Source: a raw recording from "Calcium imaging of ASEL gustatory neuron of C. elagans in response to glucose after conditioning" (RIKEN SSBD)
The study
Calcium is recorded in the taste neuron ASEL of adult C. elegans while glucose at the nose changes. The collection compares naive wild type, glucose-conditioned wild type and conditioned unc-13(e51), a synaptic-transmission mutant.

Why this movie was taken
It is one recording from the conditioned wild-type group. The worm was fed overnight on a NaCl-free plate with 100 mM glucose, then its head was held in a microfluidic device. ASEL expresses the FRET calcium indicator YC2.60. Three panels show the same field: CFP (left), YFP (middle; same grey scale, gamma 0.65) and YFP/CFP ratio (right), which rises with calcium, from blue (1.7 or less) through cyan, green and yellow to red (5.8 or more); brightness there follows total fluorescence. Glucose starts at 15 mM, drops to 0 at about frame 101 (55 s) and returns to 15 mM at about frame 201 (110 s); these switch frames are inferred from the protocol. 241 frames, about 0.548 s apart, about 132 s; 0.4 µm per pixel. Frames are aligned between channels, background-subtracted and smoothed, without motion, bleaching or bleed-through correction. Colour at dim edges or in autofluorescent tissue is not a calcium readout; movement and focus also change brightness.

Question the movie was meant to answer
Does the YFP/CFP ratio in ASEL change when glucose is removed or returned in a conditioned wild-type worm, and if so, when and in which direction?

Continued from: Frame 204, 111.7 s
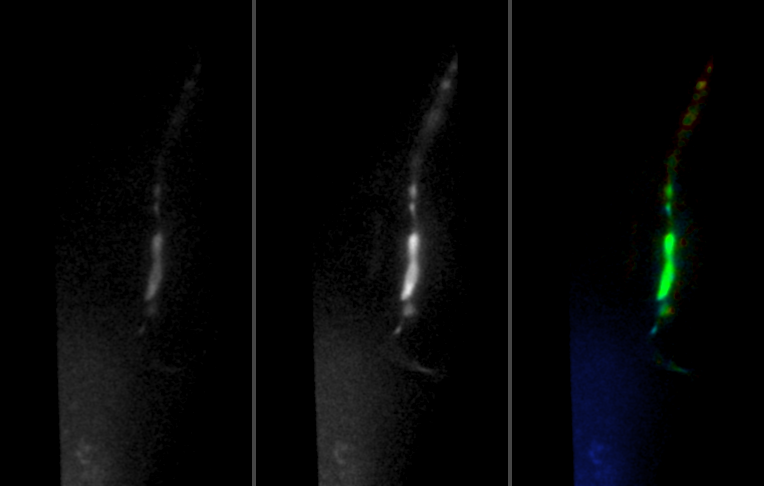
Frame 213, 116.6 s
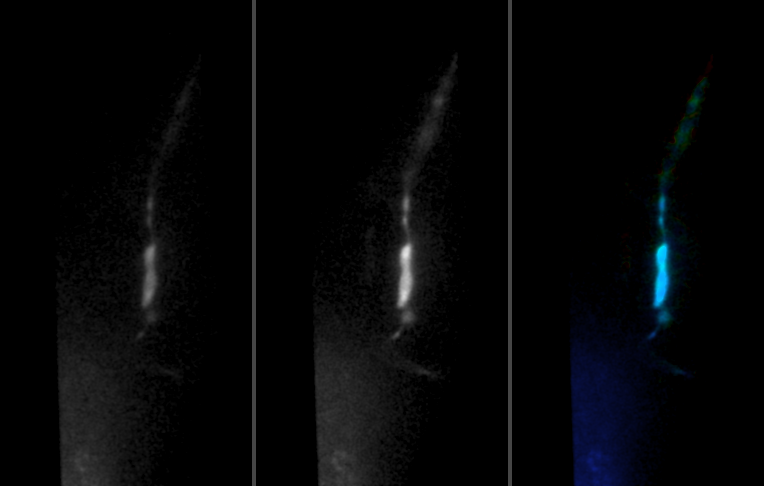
ASEL's calcium falls decisively after the inferred glucose return, so this worm now shows opposite changes to removal and return. The probable soma's YFP/CFP ratio drops along its whole length from 112.2 to about 115 s, then more slowly, ending near 2.55, well below mid-scale and slightly below the lowest pre-removal dip. This lasting fall, without rebound, weakens the idea that only the 107.8 s swing was decaying, though calcium was already declining before the switch.

CFP brightens by about a third while YFP dims slightly, as lower FRET predicts, and the nearest dendrite beads and the process behind the soma fall too. The neuron hardly moves during most of the drop; its backward shift comes only by 116.6 s. Bleaching would be unlikely to act so fast.

Returning glucose probably hyperpolarises ASEL, closing calcium channels that had kept resting calcium up while pumps continue extrusion. Whether it acts through sensory transduction, synaptic inhibition or osmotic change remains open, as does whether this undershoot lasts.

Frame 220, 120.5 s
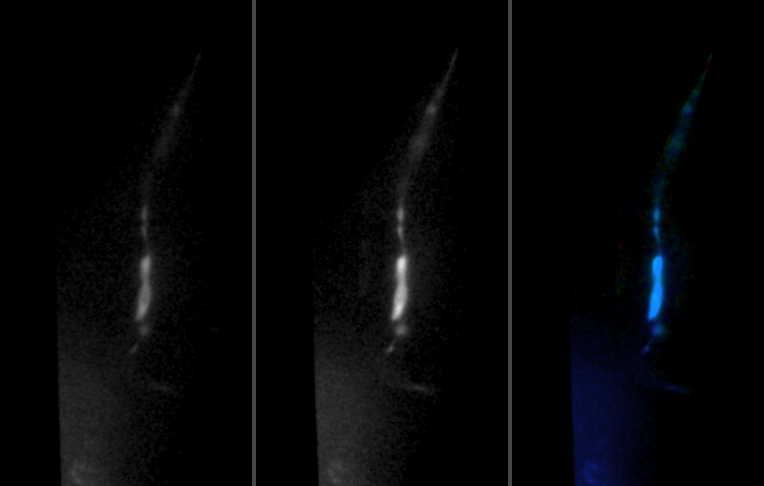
ASEL's calcium keeps falling about 10 s after the inferred glucose return, so the undershoot deepens rather than rebounding. The probable soma's YFP/CFP ratio slides smoothly along its whole length from about 2.55 to 2.25, each second's drop smaller than the last. The nearest dendrite beads and the process behind the soma fall with it, so calcium is probably being cleared throughout the cell.

Most of this drop comes before the soma's largest backward slide, by roughly a fifth of its length, so movement explains it poorly. A bright bead far along the dendrite retreats as well, so the whole neuron slides back with the head; the apparent tip stays put only because the dendrite is cut off by the edge of the field.

Sustained hyperpolarisation could keep calcium channels closed while extrusion continues, and a smoothly slowing fall is what clearance toward a new balance would give. CFP still brightens while YFP dims, so bleaching is not the main cause. The source of the inhibition remains unresolved.

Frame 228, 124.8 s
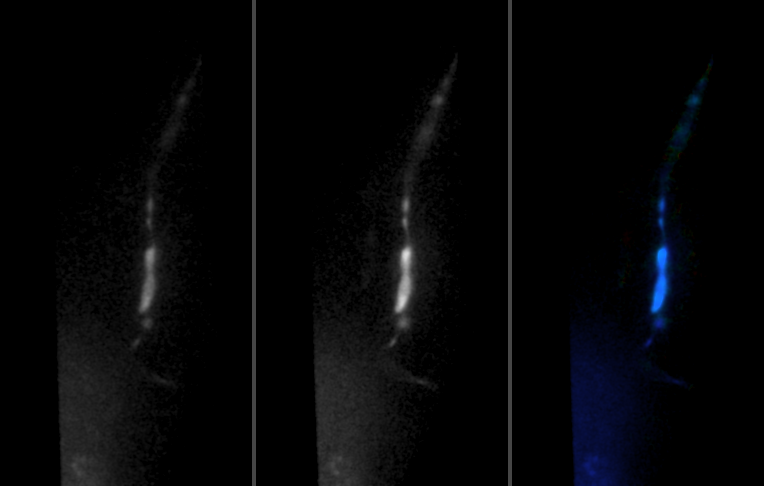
ASEL's calcium keeps sinking about 15 s after the inferred glucose return, now slowly, as the same smooth decline flattens out. The probable soma's YFP/CFP ratio eases along its whole length from about 2.25 at 120.5 s to just above 2.0 by 124.8 s. From the inferred switch on, the fall follows one exponential-like curve with a time constant near 5 s, which fits cell-wide clearance with little calcium entry. The nearest dendrite beads and the process behind the soma read lower too.

The soma first slides slightly backward, then moves toward the nose by about a sixth of its length after 123.2 s. Because the ratio still falls during that forward shift, position explains the decline poorly. The ratio also drifted slowly downward before removal, but at less than 0.01 per second, far too slowly to account for this fall.

Although glucose is presumably back at 15 mM, ASEL reads well below its starting level in the same concentration. Its calcium therefore probably reflects recent change as well as concentration, through lasting hyperpolarisation or inhibition whose source remains unknown.

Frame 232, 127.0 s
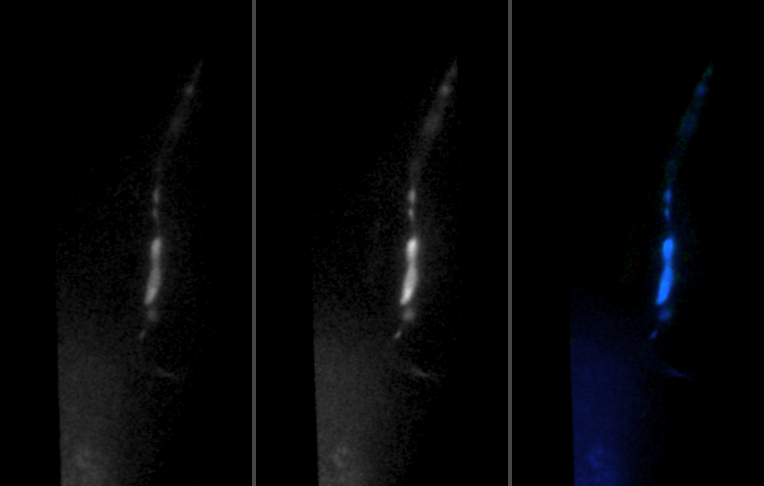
ASEL's calcium stays low about 17 s after the inferred glucose return, with no sign of recovery. The probable soma's YFP/CFP ratio stays at about 2.0 to 2.05 along its whole length to 127.0 s, a change little more than frame-to-frame variation. The soma still reads above the bottom of the display scale, so this levelling is not simply the display floor, though the indicator may respond weakly to calcium this low. Calcium entry and extrusion are probably close to balance with the cell still inhibited, completing the smooth decline that began at the inferred return.

The soma, dendrite beads and process behind it move together toward the nose by about an eighth of the soma's length. A bead far along the dendrite advances at least as much, so the head moves as a unit. Earlier forward shifts often came with higher readings; the absence of a rise here makes position an unlikely cause of the low signal.

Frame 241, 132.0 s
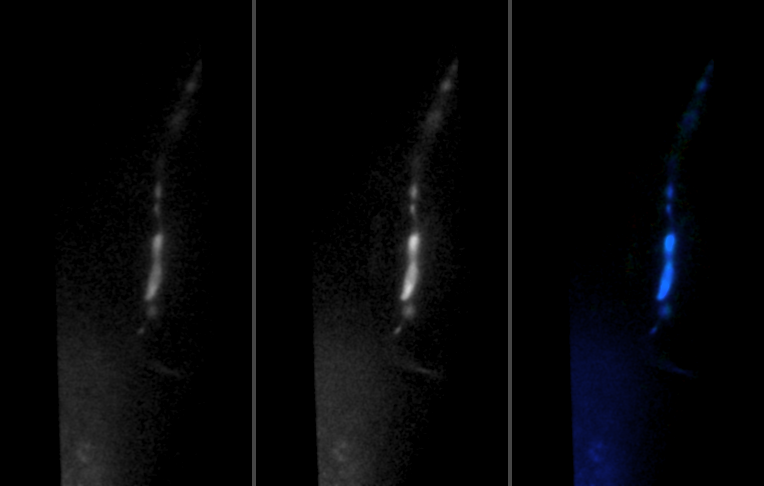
ASEL's calcium stays low to the end of the recording, about 22 s after the inferred glucose return. The probable soma's YFP/CFP ratio holds near 2.05 to 128.7 s, then slips by less than 0.1 along its whole length by about 130 s and ends near 2.0. The nearer dendrite beads also end slightly lower. Over the last 10 s YFP and CFP both dim a little, so bleaching or focus could account for so small a slip, and the level is best read as settled. The soma moves toward the nose until about 129 s and only slightly back by 132.0 s.

In this conditioned worm, ASEL calcium therefore rises on glucose removal, loses about half of that rise before return, and falls below its starting level after return, resembling an OFF response. Sustained hyperpolarisation that limits calcium entry is the likely cause of the undershoot. Recovery is not seen within the recording. This worm alone cannot show whether conditioning shapes the response, or whether sensory transduction or synaptic input drives it; comparison with naive and unc-13 worms is needed.

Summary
ASEL is a ciliated taste neuron that samples chemicals at the nose. Depolarisation admits calcium and pumps clear it, and YC2.60 reports the balance as YFP/CFP. In constant 15 mM glucose (0-54.4 s), the probable soma's ratio swung between about 2.65 and 3.85 for seconds at a time, while drifting from about 3.4 to 2.95. CFP and YFP moved in opposite directions, so these swings probably reflect fluctuating calcium entry rather than focus.

After inferred glucose removal, ASEL's calcium rose steeply between 55.5 and 57.2 s to a broad peak of about 5.8 near 61.5 s. It decayed to a wavering plateau, then fell from about 98.5 to 102 s and held near 4.4, still above every pre-removal reading. A brief swing peaked near 107.8 s. After inferred return at about 110 s, calcium fell smoothly throughout the soma and nearer dendrite, with a time constant near 5 s, passed below its pre-removal range by 116.6 s and levelled near 2.0 to 132.0 s.

This resembles an OFF response: removal probably depolarises ASEL and return probably hyperpolarises it. Voltage was not measured.

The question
Yes: in this conditioned wild-type worm, ASEL's ratio rises on glucose removal and falls on return. The rise is clear: it appears by 55.5 s, within about a second of the inferred switch, far exceeds the earlier swings and lasts until return (frames at 54.4, 60.0, 86.3 and 106.7 s). The fall is also clear: it begins at about the inferred switch, is steeper than any earlier fall and is lasting (frames at 111.7, 116.6 and 132.0 s against 0.0 s). Opposite CFP and YFP changes support FRET over movement. Exact latency stays uncertain, since the switches are inferred and a small swing was already declining. In the comparison recordings checked, two other conditioned, two naive and one conditioned unc-13 worm also rose at removal, so neither conditioning nor normal UNC-13-dependent release seems necessary for that direction. None of these shows that glucose itself, rather than osmolarity or flow, causes the response.

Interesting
1. ASEL ends well below its starting ratio in the same glucose concentration, as the five comparison worms also do. Its calcium may depend on recent concentration history, through lasting hyperpolarisation or inhibition. I am confident of the undershoot but unsure of its cause; slow baseline drift may add a little. Record several minutes after return, with no-switch and osmolarity-matched controls, and measure voltage.

2. The removal response loses about half its height before glucose returns, but the rest persists. This could be partial sensory adaptation, channel inactivation or fading synaptic drive. I am fairly confident of the partial decline, not the mechanism. Vary the glucose-free period, and compare more unc-13 worms and calcium-channel mutants.

3. Swings in resting calcium before removal are about ten times larger than any fluctuation in the late undershoot, where the decline is smooth. Hyperpolarisation might silence voltage-dependent calcium entry. The comparison worms also quieten late, but confidence in the cause is moderate to low, because the indicator may be less sensitive at low calcium. Test with long constant-glucose recordings, an indicator of higher affinity, and more unc-13 worms to ask whether the swings need synaptic input.

